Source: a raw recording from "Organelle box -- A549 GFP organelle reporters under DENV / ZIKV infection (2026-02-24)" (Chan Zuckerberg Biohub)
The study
Live A549 human lung adenocarcinoma cells, each well carrying one GFP-tagged organelle marker, were imaged in 3D on an Andor Dragonfly spinning-disk confocal as two uninfected replicate wells, one Dengue-virus well and one Zika-virus well. For this marker the archive holds 17 uninfected fields (wells A5, B5), 9 Dengue fields (C5) and 9 Zika fields (D5).

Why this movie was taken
It is one uninfected control field, from well A5, for comparison with the infected wells; it was not chosen for what it shows. Left panel: GFP-tagged RAB11A, a marker for recycling endosomes, as the archive's maximum projection, which may not span the cells' whole depth; gamma 0.7, and the brightest parts can saturate. Right panel: the same field in label-free phase, one plane, reconstructed from brightfield. Scale 0.352 µm per pixel. There are only 4 frames, at 0, 6, 12 and 18 h after the first, so cells can move, divide or detach unseen between them. Contrast is fixed across the set; bleaching, drift and focus are not corrected. No channel reports infection, and the predicted nucleus and membrane channels are not shown.

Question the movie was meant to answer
Without added virus, how do the RAB11A signal and the cells' appearance compare across 18 h, and what, if anything, changes?

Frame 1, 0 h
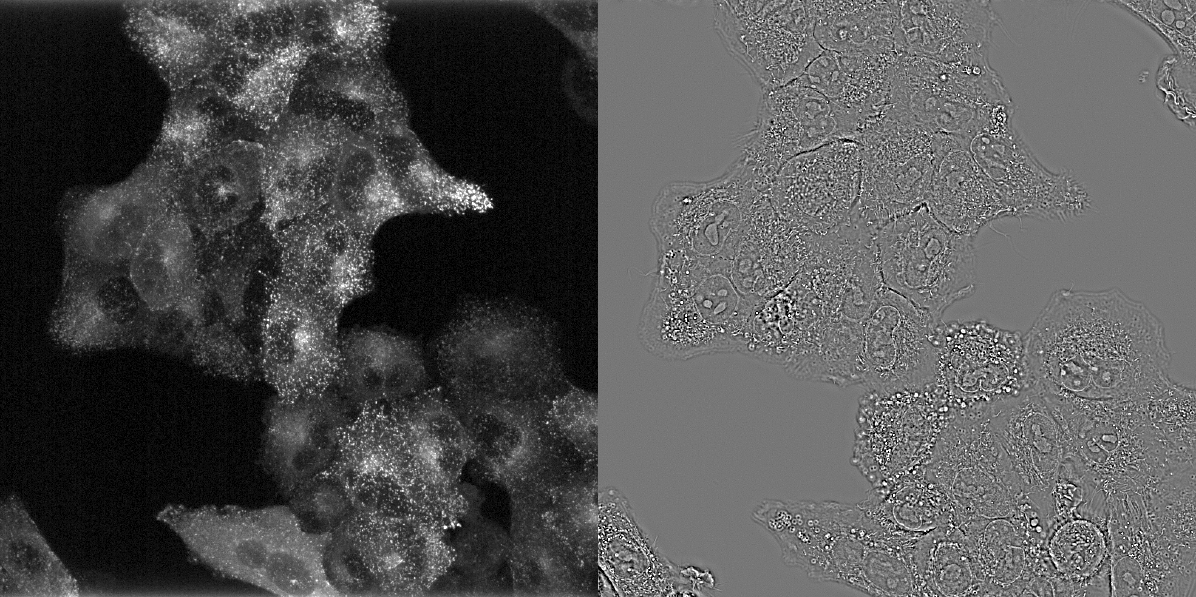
These A549 lung epithelial cells are running their recycling pathway in the absence of added virus. RAB11A is a small GTPase: in its GTP-bound form it sits on recycling endosomes and recruits motor adaptors that return internalised receptors and membrane to the surface, while an inactive pool stays in the cytosol. In other cells, these carriers gather around the centrosome and move along microtubules; at the actin-rich periphery, the RAB11A partner myosin Vb has been proposed to hold them as a tether rather than carry them outward [PMC2533098]. The 18 h series asks how stable this arrangement is without infection, as a baseline for the Dengue and Zika wells.

At the start, the cells form spread, cohesive islands with free edges, and phase shows intact nuclei with nucleoli. Many cells carry RAB11A in scattered puncta plus a hazier concentration beside the nucleus, consistent with a pericentrosomal recycling compartment. One edge cell has packed its protrusion tip with bright puncta, which suggests carriers delivered or held there, perhaps to supply membrane or integrins to a moving edge; one frame cannot show movement. Neighbours differ widely in brightness and in the balance of puncta to diffuse signal, probably reflecting uneven tagged-protein expression, although cell height could contribute. Two cells with few RAB11A puncta where the islands meet are full of refractile granules; a bright, pointed edge cell with two nuclei and mostly diffuse RAB11A carries coarse granules too. A dim cell about 20 µm across is already rounded within the lower island, so cells vary before any time has passed.

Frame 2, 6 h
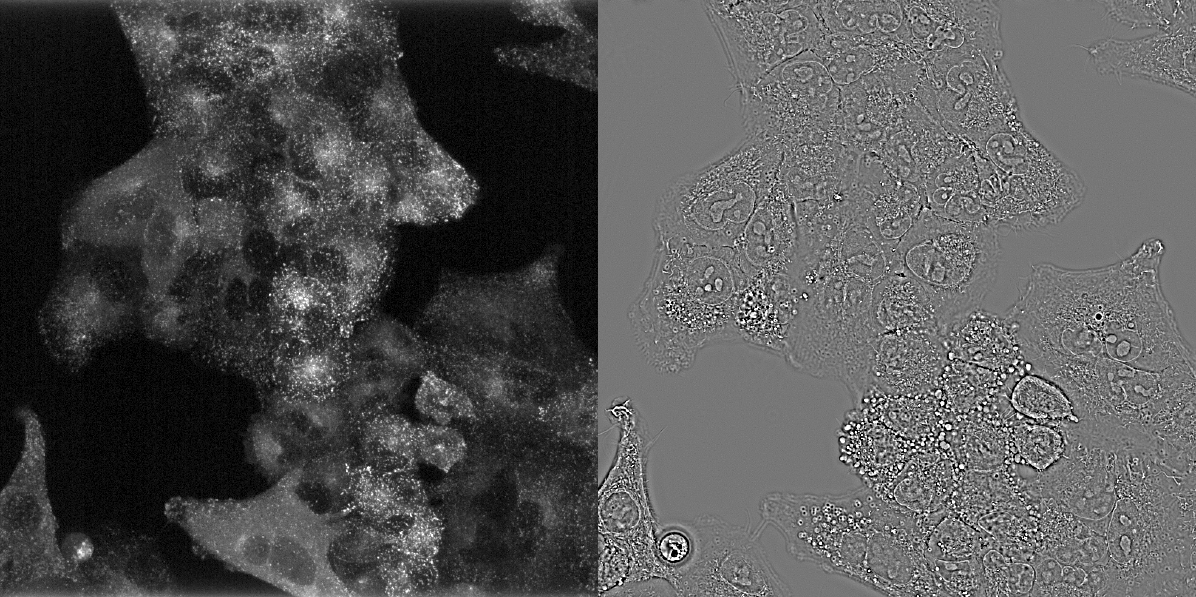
The cells keep the same recycling layout while the sheet around it is rebuilt. Cell-free area falls from about a third of the field to a quarter as edges advance. RAB11A still forms scattered puncta around a juxtanuclear concentration, and in much of the upper island these foci now stand out one per cell, which fits a pericentrosomal compartment. The pointed edge protrusion with its packed tip has given way to a broad, blunt front, with its puncta now spread along the margin and through the cytoplasm. If this is the same cell, that tip store was temporary, perhaps because carriers disperse as the edge widens.

Below the upper island, a dim cell has spread into a large, cornered lamella. Beside the granule-rich cells sit two compact, sharply outlined cells with bright RAB11A, each with a central spot. They could be recent daughters re-spreading, but no division was captured, and their thickness may add brightness. The granules now fill a broader patch, with seams marking several adjoining cells where two stood at 0 h. Division of granular cells or new granules in neighbours could explain this, and a small focus change could exaggerate it. A small round body, about 10 µm across, near the lower free edge could be a dying or, less likely given its size, a mitotic cell.

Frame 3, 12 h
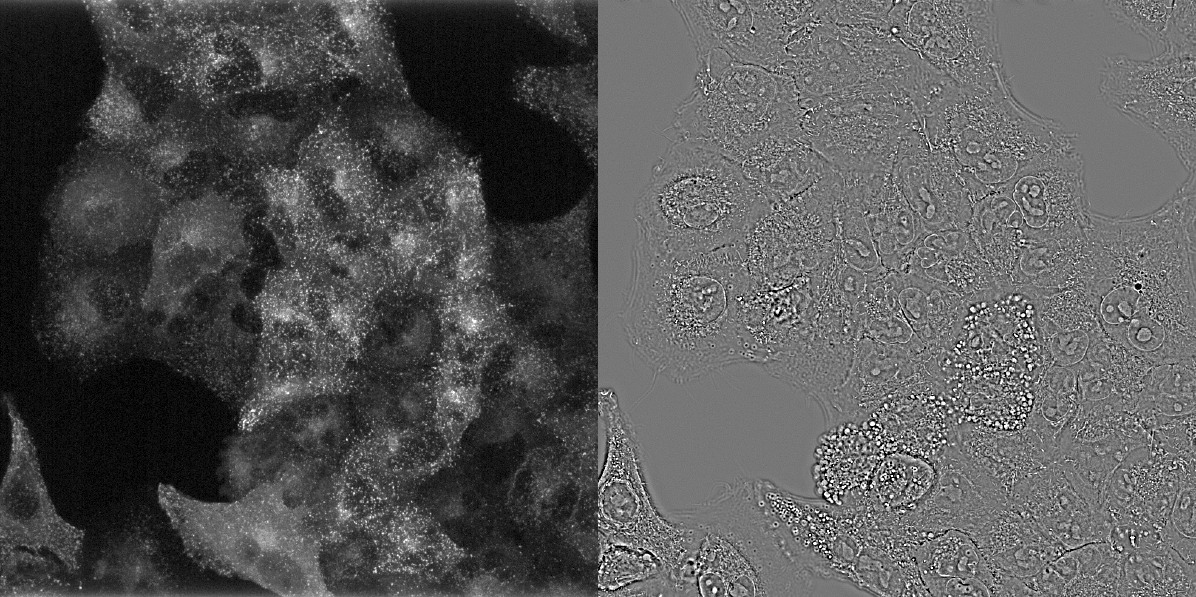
The cells have joined two fronts into one sheet: the upper island's blunt front and the dim lamella that faced it at 6 h now meet, so the gap between them has closed and the remaining free edge is a smooth concave arc. Probably protrusion brought the fronts together and adhesion then replaced their free margins. Cell-free area is down to about 15% of the field. Marginal RAB11A puncta have faded at the joined front, yet a bright cell on the lower side of the upper island now packs puncta into the narrow end facing the other gap, so dense stores appear at new free edges while older ones disperse. Bright cells abut dim ones at sharp borders, as expected if tagged-protein level is set cell by cell. Puncta and juxtanuclear foci persist throughout.

The two compact cells are gone as such. Two flatter bright cells nearby, each with a focus beside the nucleus, may be them after spreading, which would fit recent daughters without proving it. The granule-rich cells now form two lobes that still meet at a narrow contact. Both lobes have few RAB11A puncta, and their granules do not stand out in RAB11A, so the granules are probably another compartment, perhaps lipid droplets or vacuoles. One granular cell in the lower lobe has become compact and sharply outlined, about 20 µm across, with a nucleus still excluding RAB11A, so it is not clearly mitotic. The small round body has left the field or detached, leaving its identity open.

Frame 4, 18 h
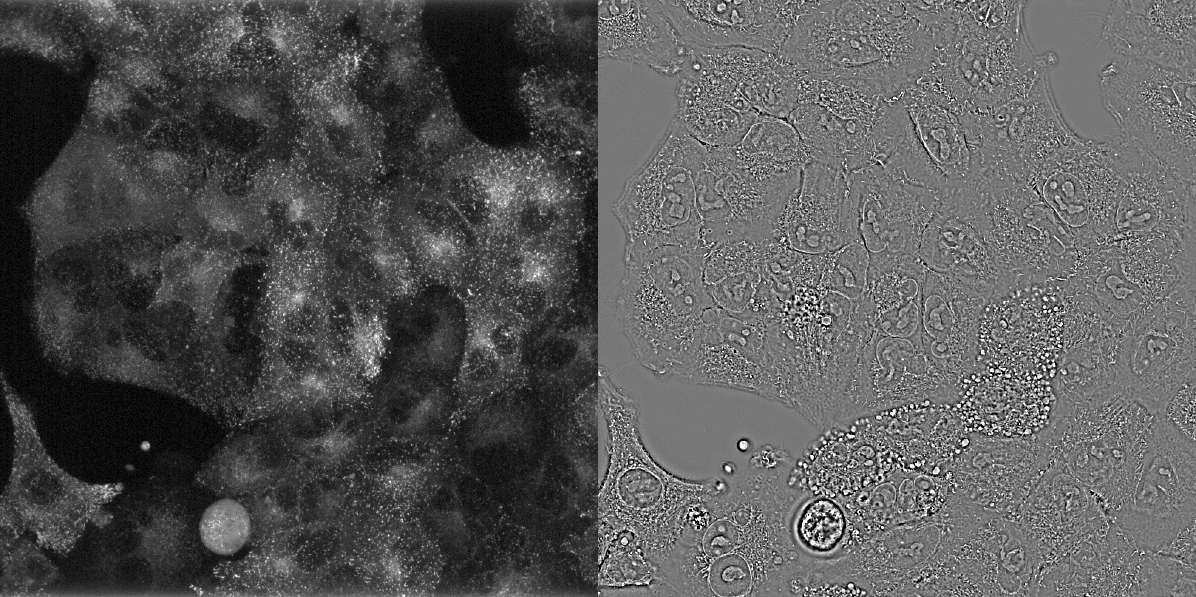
The cells keep closing the sheet without changing their recycling layout: neighbouring cells advance around both the upper gap and the gap on the other side of the island, and cell-free area falls to about 6% of the field. RAB11A puncta and juxtanuclear foci still mark many cells. One bright cell packs puncta densely against a dim granule-rich neighbour, and an edge cell beside the lower gap packs them into its gap-facing end, perhaps local carrier stores like the earlier edge tips, although overlap or thickness could contribute. The granule-rich cells form a touching chain and still have few puncta, consistent with their granules not being recycling endosomes. Where one granular cell was compact at 12 h, closely set nuclei now lie in flatter cytoplasm; a division is possible but was not captured.

Near the lower free edge, a smooth, spherical cell about 18 µm across lies where the bright, pointed, two-nucleus cell lay at 12 h, and may be that cell. Its RAB11A is mostly diffuse with some puncta, as the pointed cell's was, its thickness adding brightness, and phase shows coarse internal granules like those that cell already carried. Neither feature therefore marks death. Mitotic rounding, detachment and early death all remain possible; no chromosome plate or blebbing is clear. Small RAB11A-bearing bodies nearby could be cell fragments.

Across 18 h without added virus, cell arrangement changes far more than RAB11A organisation. Rounding, granules and uneven brightness therefore occur without added virus.

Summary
RAB11A cycles between an active, membrane-bound form on recycling endosomes and an inactive cytosolic form; in other cells, its carriers gather near the centrosome, move on microtubules and are held at peripheral actin while receptors and membrane return to the surface. In these uninfected A549 cells, scattered puncta plus a juxtanuclear concentration appear in many cells at all four times, consistent with that layout. The sheet around it is remodelled: cell-free area falls from about 34% of the field to 25, 15 and 6%. At 0 h one pointed protrusion is packed with RAB11A puncta. By 6 h a blunt front lies there, its puncta more spread out, and a facing cell has extended a lamella. By 12 h these fronts have joined, while another cell packs puncta into an end facing the other gap. Granule-rich cells with few RAB11A puncta are present throughout; they fill a broader patch by 6 h and form two touching lobes by 12 h. By 18 h a round cell with mostly diffuse RAB11A lies where a bright, pointed, two-nucleus cell had been. Divisions probably help fill the sheet, but none was captured.

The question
Partly answered. All four frames show that RAB11A's basic organisation persists for 18 h: puncta, juxtanuclear foci and strong cell-to-cell differences remain. The cells' appearance changes more, with edge remodelling at 6 h, joined fronts at 12 h, and a fuller sheet with one rounded cell at 18 h. Mean RAB11A signal over the cells falls about 12%, and the brightest puncta about 20% in contrast. Another field of the same well loses a similar share of mean signal but keeps its bright puncta, and two fields of the other uninfected well do not lose mean signal. Loss of the packed tip, cell flattening, cell exchange or focus could explain the fall here, with bleaching not excluded, so I would not call it reduced RAB11A. Six-hour gaps hide carrier movement and most cell histories. One field cannot define the baseline range or show how infected wells differ.

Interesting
First, RAB11A puncta pack into a free protrusion at 0 h, a gap-facing end at 12 h and the gap-facing end of the lower edge cell at 18 h. Similar packed tips appear in other uninfected fields of both wells, so the pattern needs no infection. It could be carrier delivery or actin tethering at a moving edge, or retention in a retracting one; good confidence in the pattern, low in its function. In other work on A549 cells, depleting the RAB11 effector RCP slows migration [PMC5739595]. Imaging every few seconds with an integrin recycling assay, with and without RAB11A knockdown, would test it.

Second, the touching granule-rich cells have few RAB11A puncta beside brighter neighbours. They may be a lipid-storing or vacuolated state, or simply low expressers. The link is not general, because the bright, pointed cell is also coarsely granular. Long-cultured A549 cells do build lipid droplets and multilamellar bodies [PMC5085087], but nothing here identifies the granules. Lipid-droplet and lysosome dyes plus antibody staining of total RAB11A would separate these.

Third, the bright, pointed cell had two nuclei, largely diffuse RAB11A and coarse granules from 0 to 12 h, before the rounded cell appeared. If they are the same cell, these features preceded rounding and do not indicate death; excess tagged protein or stress might link them, or it may have entered mitosis; low confidence. Tracking every few minutes with DNA and caspase reporters, across expression levels, would test this and distinguish death from mitosis.

